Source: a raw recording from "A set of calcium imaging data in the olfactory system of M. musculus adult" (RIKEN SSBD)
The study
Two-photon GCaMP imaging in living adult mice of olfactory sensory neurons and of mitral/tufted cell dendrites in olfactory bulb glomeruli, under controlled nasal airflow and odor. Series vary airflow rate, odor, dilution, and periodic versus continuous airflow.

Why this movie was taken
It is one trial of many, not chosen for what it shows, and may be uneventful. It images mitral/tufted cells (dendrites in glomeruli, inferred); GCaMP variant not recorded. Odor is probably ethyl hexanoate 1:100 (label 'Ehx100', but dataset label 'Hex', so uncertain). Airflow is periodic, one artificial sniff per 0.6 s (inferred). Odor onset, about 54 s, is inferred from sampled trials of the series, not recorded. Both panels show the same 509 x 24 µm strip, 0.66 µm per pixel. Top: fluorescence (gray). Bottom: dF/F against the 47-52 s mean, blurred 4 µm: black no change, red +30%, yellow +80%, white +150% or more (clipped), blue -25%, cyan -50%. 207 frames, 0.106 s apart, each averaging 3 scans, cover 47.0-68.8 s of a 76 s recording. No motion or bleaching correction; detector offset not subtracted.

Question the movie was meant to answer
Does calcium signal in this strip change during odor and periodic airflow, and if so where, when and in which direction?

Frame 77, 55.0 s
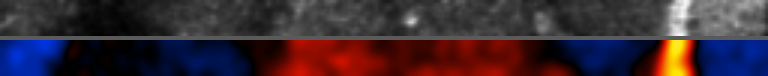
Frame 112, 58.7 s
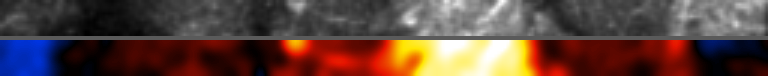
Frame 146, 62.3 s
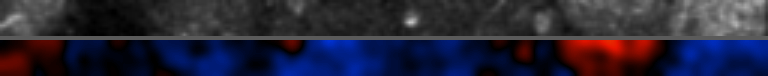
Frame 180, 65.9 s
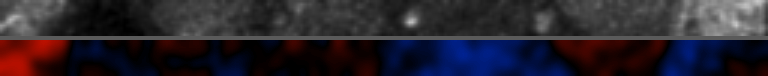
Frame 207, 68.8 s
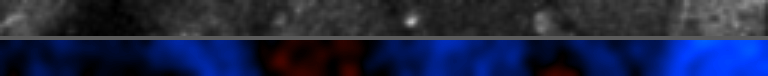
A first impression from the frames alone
A compact element builds up slowly during odor and outlasts it by about 3 s. Seen: this element does not stand out in the first-sniff surge of its unit. It emerges by about 56.3-56.9 s and stays near 50-80% above its mean from 57.6 to 60.7 s. It then remains the only clearly raised point in a unit that has fallen below its mean, at 61.3, 61.9, 62.3, 62.6, 63.2 and 63.7 s, and still faintly at 64.4 s. The large responder is back at baseline by about 61.8 s, so indicator decay in the tuft cannot set this time course. Its surroundings are low, so scattered light cannot either. The notes do not separate it from its unit. Inference: it may be a juxtaglomerular cell body (external tufted, periglomerular or short-axon) or a thick dendrite. It would either integrate input over sniffs and clear calcium slowly, or keep firing after odor. If it is inhibitory, its persistence coincides with the undershoot around it, which would make it a candidate source, but that is only a guess.

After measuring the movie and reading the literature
A probable cell stays raised after the smell
In one recording from a mouse's smell centre, a small spot that is probably a cell body lit up with each artificial sniff of odor and, after the odor, stayed slightly brighter than before while the tissue around it went dim.

One element in one trial was tested; no repeat or blank movie exists here, so the finding cannot be generalised, and cell identity and mechanism stay untested.

The element is real: a triangular, soma-sized shape at the upper strip edge whose apex is visible before odor. After odor it stands above its surround. Element minus ring exceeds every pre-odor frame in 24 of 24 frames from 61.9 to 64.4 s, then 10 of 15 and 6 of 27. No other position of the same ROI along the strip edges reaches its value.

The description of its time course needs correction. It is not absent from the first sniff: its raw peak there is 75-90% of maximum, depending on the ROI and reference, and raw peaks show no significant trend over ten sniffs. Ring-subtracted peaks do grow (rho 0.70, p 0.025) and raw troughs lean upward (p about 0.12), so some build-up is not excluded; but the ring collapses after sniff 1, from 281 to 75 au, which alone makes the difference grow. The unit adapts and the element much less.

Nor is the tail a 3-s decay. At odor end the element falls as fast as the large responder (tau 0.26 against 0.29 s), to +8%, then returns to about +20% and stays near there until about 68.5 s. The surround undershoots to -32% and recovers by about 64.6 s, which is mainly why the contrast fades. Without subtraction the whole element exceeds all pre-odor frames in only 4 of 11 frames at 61.9-63 s; the body part does in 11 of 11. Nine compact spots show a post-odor excess, this one the strongest.

Could processing have made it? Each frame averages three scans and the display is smoothed; this cannot create seconds of difference. The pseudocolor map, scaled to a 47-52 s mean without offset subtraction, does exaggerate contrast in a dimming surround, and black in it hides small residues. The undershoot and tail are also present in the gray panel, without clipping. In-plane shifts and blur are too small (at most 7 au); an axial shift revealing a new structure cannot be excluded.

The best reading, by inference, is a labelled cell body or thick dendrite that adapts less than the surrounding tuft, does not undershoot and keeps a small residue. Slow clearance, resumed firing and drift cannot be told apart. An inhibitory source of the undershoot has only coincidence behind it.

The nearest opened paper, PMC4219419, already reports mitral cells and glomerular interneurons with slow rise and decay; PMC6397951 reports likely persistence after odor. What is left is a single-trial contrast between an element and its own neuropil.

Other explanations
1) Mostly neuropil undershoot creating apparent contrast. FOR: contrast fades as the surround recovers; growth over sniffs depends on the reference; raw whole-element excess is modest (4 of 11 frames above pre-odor maximum at 61.9-63 s). AGAINST: body alone exceeds pre-odor maximum in 24 of 24 frames at 61.9-64.4 s, and the outside flank does not dim. Explains the fade, not the whole tail. About 20% as sole cause.
2) Focus or motion. FOR: the outline is clearer after 56 s, no motion correction, single plane; a structure rising into focus would also give a tail map unlike the resting image (r = 0.17). AGAINST: landmarks move 0.4-0.7 px after odor; shifts or blur up to 2 px of the resting image change element minus ring by -7 to +2 au only; the same shape pulses with sniffs. About 10%. The simulation cannot exclude an axial change revealing a structure absent from the resting image.
3) Slow drift unrelated to odor. FOR: raw level stays about +20% to 68.5 s. AGAINST: no drift before odor (209.4 vs 209.2 au in the two halves). About 10%, late plateau.
4) Inhibitory cell causing the undershoot. FOR: coincidence in time. AGAINST: the recording is thought to be of M/T cells; its raw residue is smallest when the undershoot is deepest. About 4%, untested.
5) Scatter from the large responder. AGAINST: that responder is at baseline by 61.8 s. About 1%.

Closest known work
Nearest: PMC4219419 (opened, passages only): two-photon imaging of tufted cells, mitral cells and glomerular interneurons. Interneurons had heterogeneous transient kinetics; mitral cells and interneurons were adaptive, stable, or showed slow rise and slow decay, while tufted cells adapted fast with fast on/off kinetics. Same: cells near glomeruli differ in sustained and decay kinetics. Left as new: one soma-like element compared with its own surrounding neuropil under artificial sniffs, raised while the neuropil undershoots; one trial.
PMC6397951 (opened, passages): juxtaglomerular transients decline at various rates and a minority likely persist after odor. Same: persistence. Differs: no regular respiration locking in its cellular recordings; this element is strongly sniff-locked.
PMC6597857 (opened, passages): artificial inhalation with GCaMP6f; sister tufted cells and PG somata of one glomerulus differ in dynamics and duration. Same: diversity within a glomerulus. Differs: per inhalation, not after odor.
PMC3578271 (opened, passages): ON, OFF and inhibited juxtaglomerular cells near glomerular borders. Differs: this is an ON response with a residue, not a clear OFF response.
PMC3610170 (opened, passages): M/T glomerular imaging; apparent offset responses can come from sniff bursts. Differs: airflow is controlled here.

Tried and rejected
Motion and blur simulations on the resting image: at most 7 au, too small. Repeated frames: none; clipping: none in the element at the bright end or the dark end, 0.8% of pixels in the large responder. Single-exponential tail on the raw trace: 24 ± 16 s, not usable. Sniff-phase comparison: delays 0.46-0.51 s, differences below the 0.106 s frame step, so no latency claim. My first draft said the first sniff already gave full size and that growth over sniffs largely disappears with an outside reference; a check narrows this to 75-90% of maximum with no significant trend in raw peaks. Two searches for the source paper failed.

